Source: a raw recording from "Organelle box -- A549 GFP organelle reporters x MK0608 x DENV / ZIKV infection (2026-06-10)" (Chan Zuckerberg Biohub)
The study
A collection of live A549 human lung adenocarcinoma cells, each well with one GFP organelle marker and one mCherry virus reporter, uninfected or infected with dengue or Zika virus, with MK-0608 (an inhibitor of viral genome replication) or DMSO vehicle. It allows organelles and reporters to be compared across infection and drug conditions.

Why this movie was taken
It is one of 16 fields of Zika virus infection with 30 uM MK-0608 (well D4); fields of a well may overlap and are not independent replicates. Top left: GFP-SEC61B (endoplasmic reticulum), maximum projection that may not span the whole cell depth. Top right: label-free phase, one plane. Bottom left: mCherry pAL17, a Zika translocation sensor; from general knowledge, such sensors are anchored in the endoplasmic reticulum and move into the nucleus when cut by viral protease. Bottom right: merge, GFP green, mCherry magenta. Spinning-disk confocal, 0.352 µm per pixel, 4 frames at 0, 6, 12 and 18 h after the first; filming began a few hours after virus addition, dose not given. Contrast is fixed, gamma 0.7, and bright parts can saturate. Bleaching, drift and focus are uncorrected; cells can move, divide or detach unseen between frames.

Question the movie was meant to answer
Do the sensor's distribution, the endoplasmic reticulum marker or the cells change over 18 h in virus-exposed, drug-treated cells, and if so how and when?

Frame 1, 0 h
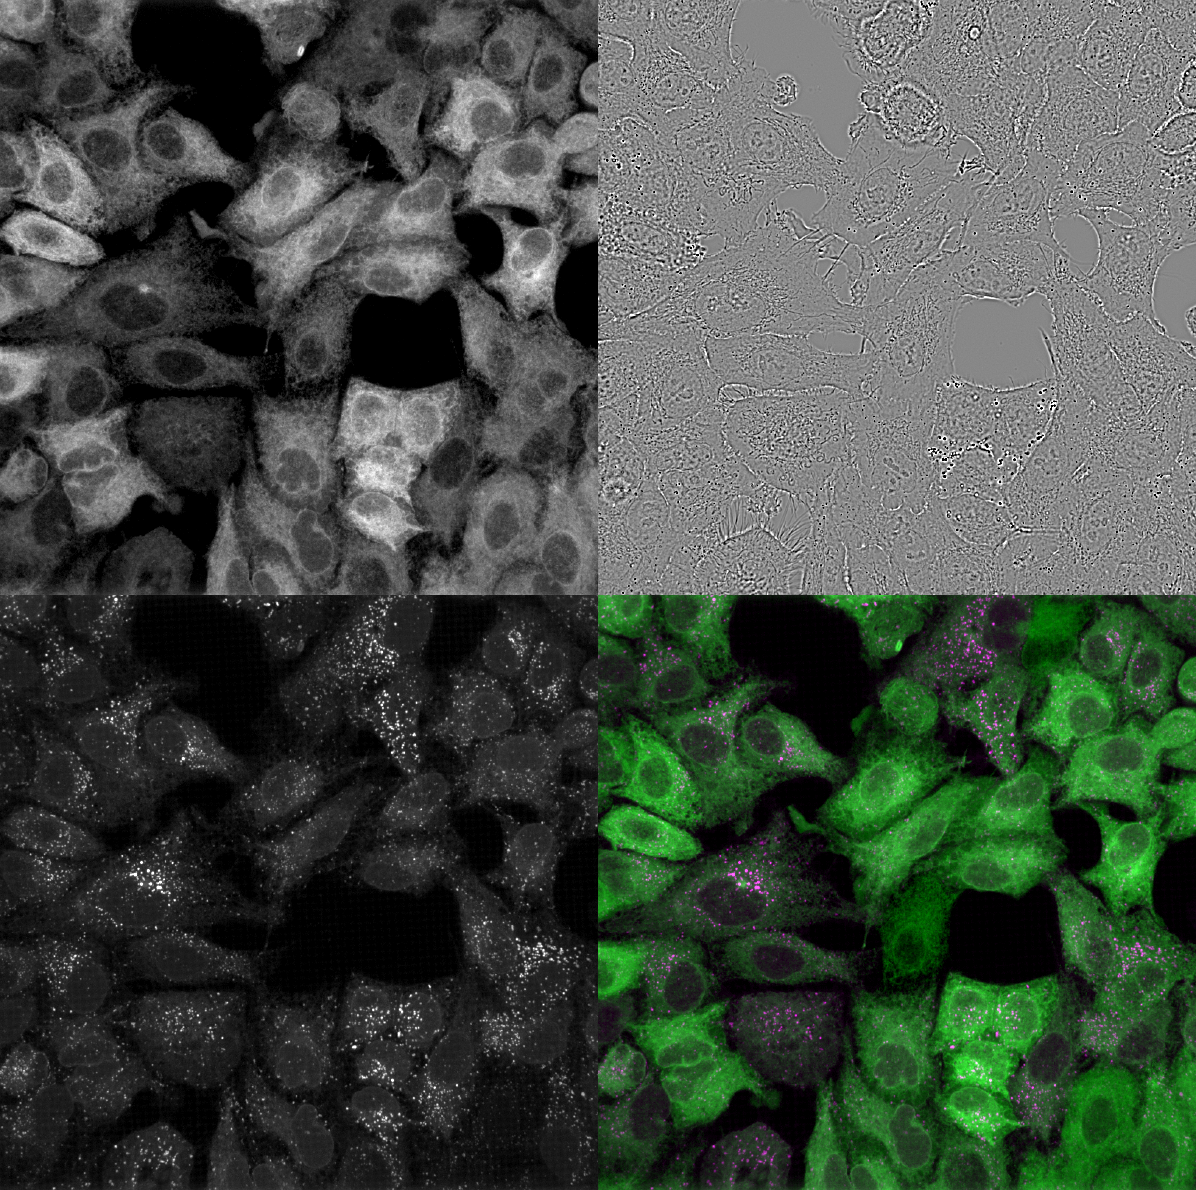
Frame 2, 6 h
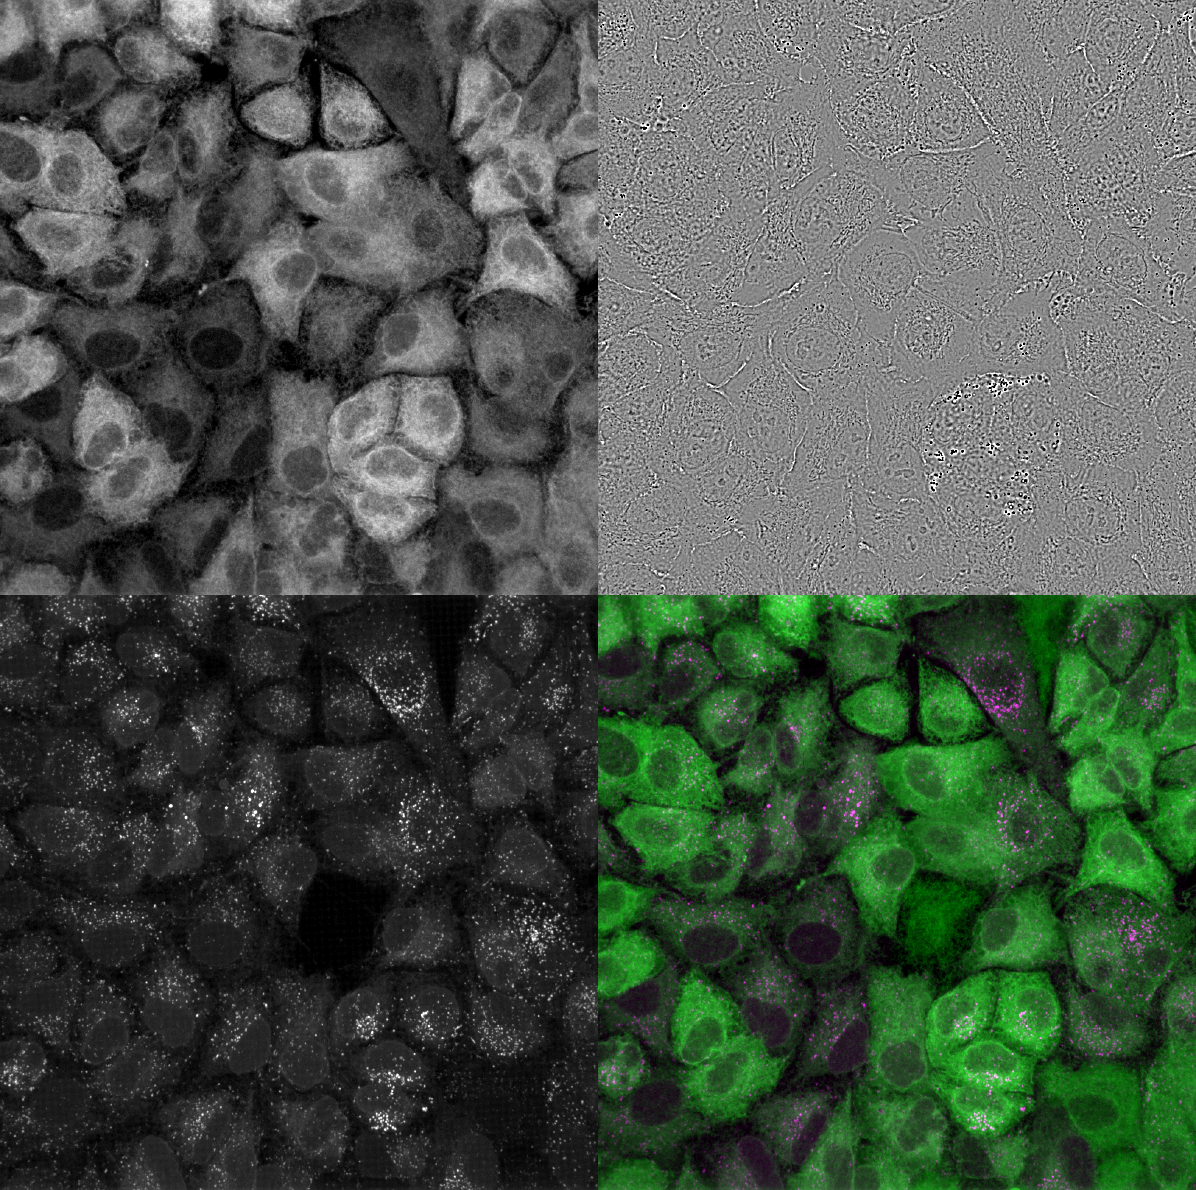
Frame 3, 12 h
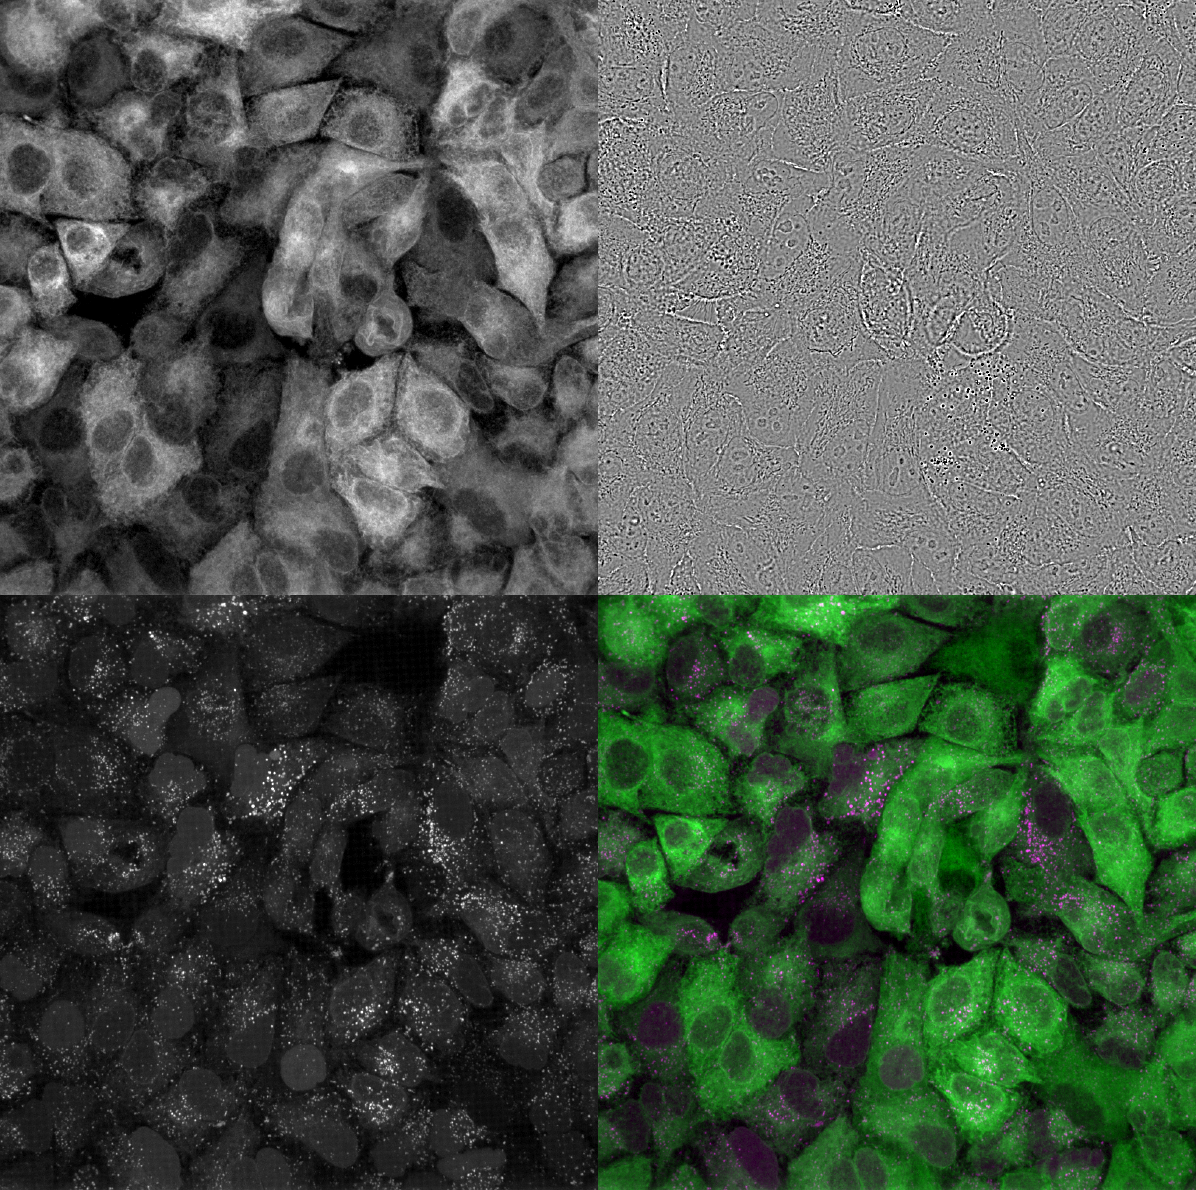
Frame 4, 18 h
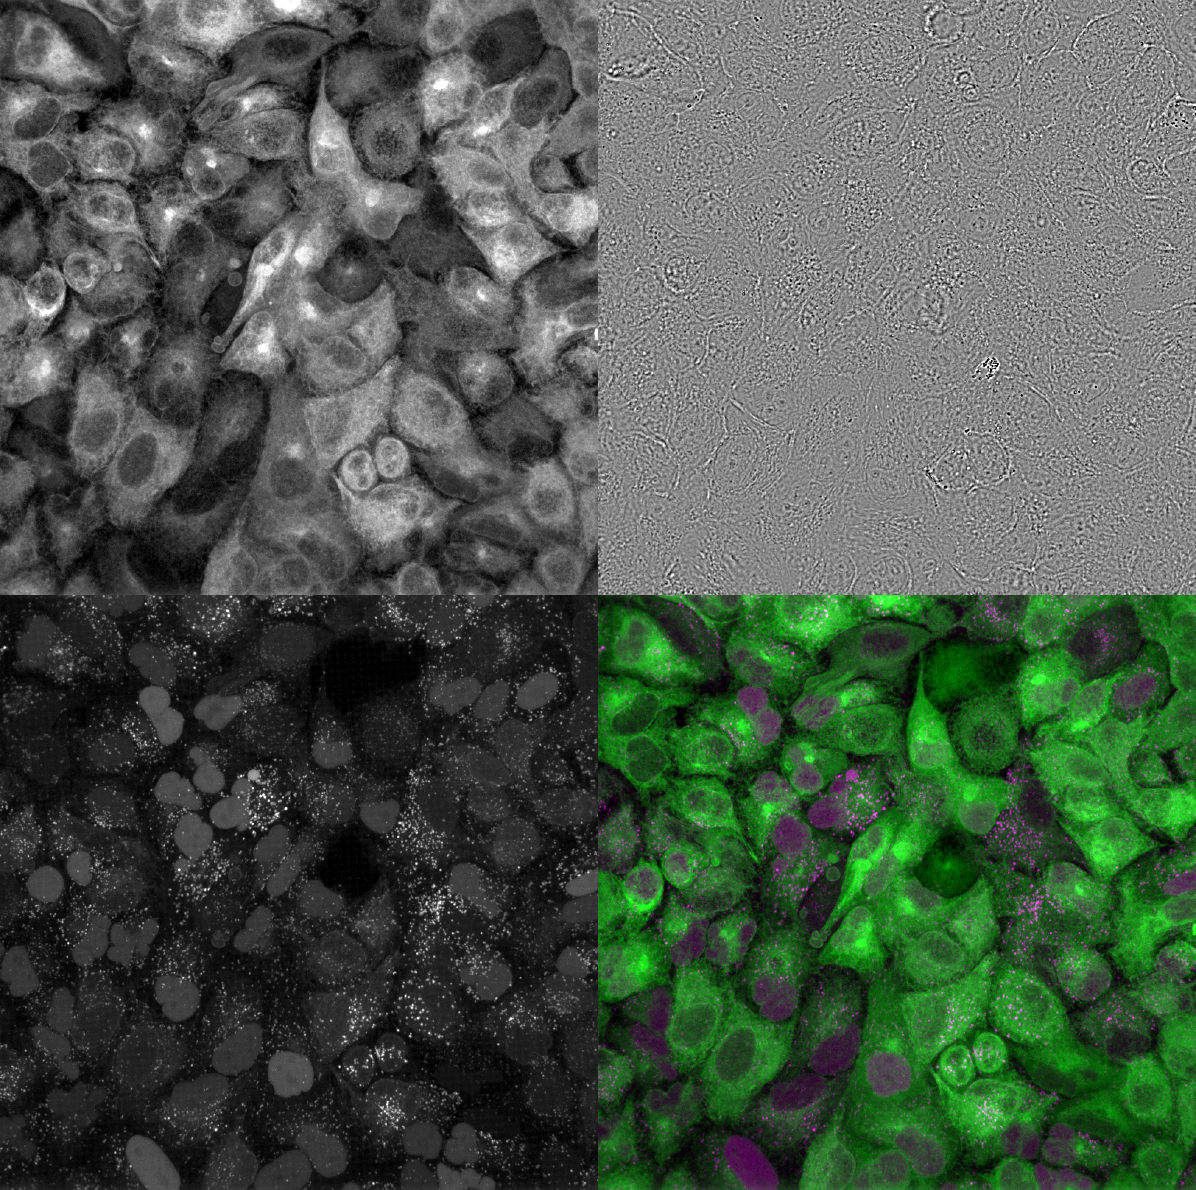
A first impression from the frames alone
SEC61B changes from an extended network to a single compact mass beside the nucleus. The frames show broad SEC61B networks at 0 and 6 h, loose patches in a few cells at 12 h and compact bright masses in many at 18 h, some sitting in nuclear indentations. Other work describes perinuclear Zika replication compartments. Per the notes, uninfected wells almost lack these masses. Inference: ER membranes are gathered to one side despite the replication inhibitor. Projection through a thicker, crowded cell could exaggerate brightness.

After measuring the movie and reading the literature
Zika's ER clump appears late under drug
In both Zika-exposed, drug-treated fields examined, the endoplasmic reticulum gathered into bright clumps beside nuclei by 18 h, as it already had by 6 h in both infected fields without drug, while neither uninfected field showed a rise; only one well was filmed per condition, so it is not proven that the drug caused the delay.

No stain, z-stack or replicate well was available, so what follows establishes a virus-associated change of ER shape, not its molecular content or what delays it.

The masses are real. In the main field SEC61B is a broad network at 0 and 6 h; at 12 h a few cells have loose patches, and by 18 h many have a bright solid mass by the nucleus. A detector for solid objects at least 2.8 µm wide counts 10, 3, 19 and 32; another field of the well gives 5, 12, 20 and 45. The network persists around them and some cells hold several patches, so 'a single mass' is too tidy.

They go with virus: counts rise in 4 of 4 infected fields and 0 of 2 uninfected fields (2 wells each). The uninfected fields reach similar confluence, and one is as bright as the main field, which argues against crowding and projection as the cause. Projection can still exaggerate contrast, and thickness was not measured.

At 18 h with drug, 22 of 32 and 26 of 45 masses sit beside nuclei filled with protease sensor, against 23% and 30% of control cytoplasm. This link is limited: at 12 h only 3 of 19 and 2 of 20 do, and in one DMSO field at 6 h there is none (2 of 46). Masses preceding detectable sensor could explain this, but that was not tested by tracking.

The useful comparison is with infected cells lacking drug. There, masses already number 39 and 46 at 6 h, about what the drug fields reach at 18 h. The lag is roughly 12 h at 6 h sampling. Incomplete inhibition is the simplest reading: in Vero cells the compound cut Zika RNA by 1.7 log10 at 22 µM, though antigen was almost absent at 11 µM. Well differences, or proteins from incoming genomes acting without replication, as dengue expression systems permit, remain possible.

The phenomenon is known: the nearest paper shows Zika gathering ER into perinuclear compartments from 16 h after infection, and a dengue reporter linked sensor translocation to perinuclear ER brightness. I found no printed case under this inhibitor in ten searches (30-32 and the abstracts they returned). What is left as new is a late appearance in one drug-treated well.

A hint that drug shrinks the mass relative to the sensor holds against DMSO at 12 h but is mixed against DMSO at 18 h, so it is a lead only.

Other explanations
1. Thickness, crowding or maximum projection. Predicts masses in dense uninfected layers. Uninfected fields at 18 h have empty area 0.025 and 0.029 vs 0.020 in main and 4 and 8 masses vs 32. The uninfected + drug field is dimmer (mean 0.185 vs 0.242), which the detector's absolute floor penalises, but the uninfected DMSO field is as bright (0.252) and also flat. C4_4 has masses at 6 h with empty area 0.044. Projection and thickness can exaggerate contrast; thickness was not measured, so the normalisation named by the first reader could not be run. As main cause 0.05.

2. Drug effect on ER. 7/10/8/4 in uninfected + drug; masses strongest without drug. 0.02.

3. Rounding, dividing or dying cells. Some detected objects are rounded cells, blebs or vesicles; their share was not counted. DMSO cells at 12-18 h often look diffusely GFP-filled, so cytopathic change may contribute. 0.07.

4. GFP-SEC61B stacking (organised smooth ER). Bright uninfected cells stay reticular; virus-triggered stacking of the tag is not excluded. 0.06.

5. Proteins from input genomes remodel ER without genome replication. Precedent by EM in dengue expression systems. Not separable here from partial drug escape; 0.1-0.15, overlapping the main explanation.

6. Bleed-through. Red in masses is 1.3-1.4x surround at 18 h; puncta or GFP crosstalk possible. Uninfected cells with juxtanuclear red puncta have no such count rise. 0.01.

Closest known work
Nearest: PMC10754076 (opened in passages). Live super-resolution of Zika-infected HeLa cells with an ER marker: ER clusters grow, merge and converge into perinuclear main replication compartments, rising from 16 hpi, >80% of cells at 32 hpi; expressed NS proteins make similar clusters. Same: location and ER concentration. Differs: cell, marker; passages read test bortezomib, a fatty-acid synthase inhibitor and cytoskeletal drugs, not a nucleoside polymerase inhibitor. It cites work that compartments form without NS5 activity. Left as new: only the late appearance under MK-0608, in one well.

PMC9640912 (opened): dual reporter in dengue; nuclear sensor correlates with perinuclear ER intensity per cell. U2OS, dengue, no inhibitor in passages read.

PMC4862633 (opened): 7DMA inhibits Zika in Vero; no ER imaging in passages read.

PMC6508626 (opened): dengue polyprotein forms vesicle packets without RNA replication, by EM.

PMC5915449 (opened): Zika RNA and dsRNA in perinuclear factories from 12 h in Vero 76; no drug in passages read.

PMC7708840, PMC11915877, PMC8435300 (abstracts only): dense central ER matrix; JEV NS1 concentrating perinuclear ER; factories of deranged ER by tomography.

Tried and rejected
- First detector (local median ratio without opening) counted nuclear rims and gap edges: 70 at 0 h and 70 at 18 h in main. Replaced by the solid-object detector, which does find the visible cases in C4.
- First per-nucleus association: no significant contingency table in any field (main 18 h 9/14/0/4, p=0.27; D4_5 18 h p=1), because it segmented almost only bright nuclei; it also crashed on the last field. Replaced by the control-point test of a check, chosen after seeing that failure.
- A check returned nothing (too slow).
- Mass-sensor association before 18 h in the drug arm: not supported.
- Indentation caused by the mass: not established.
- 'Smaller under drug' as a per-cell claim: withdrawn, since the DMSO 18 h comparison is mixed.
- Not run: tracking of single cells, thickness normalisation, fraction of cells with masses, further control fields.

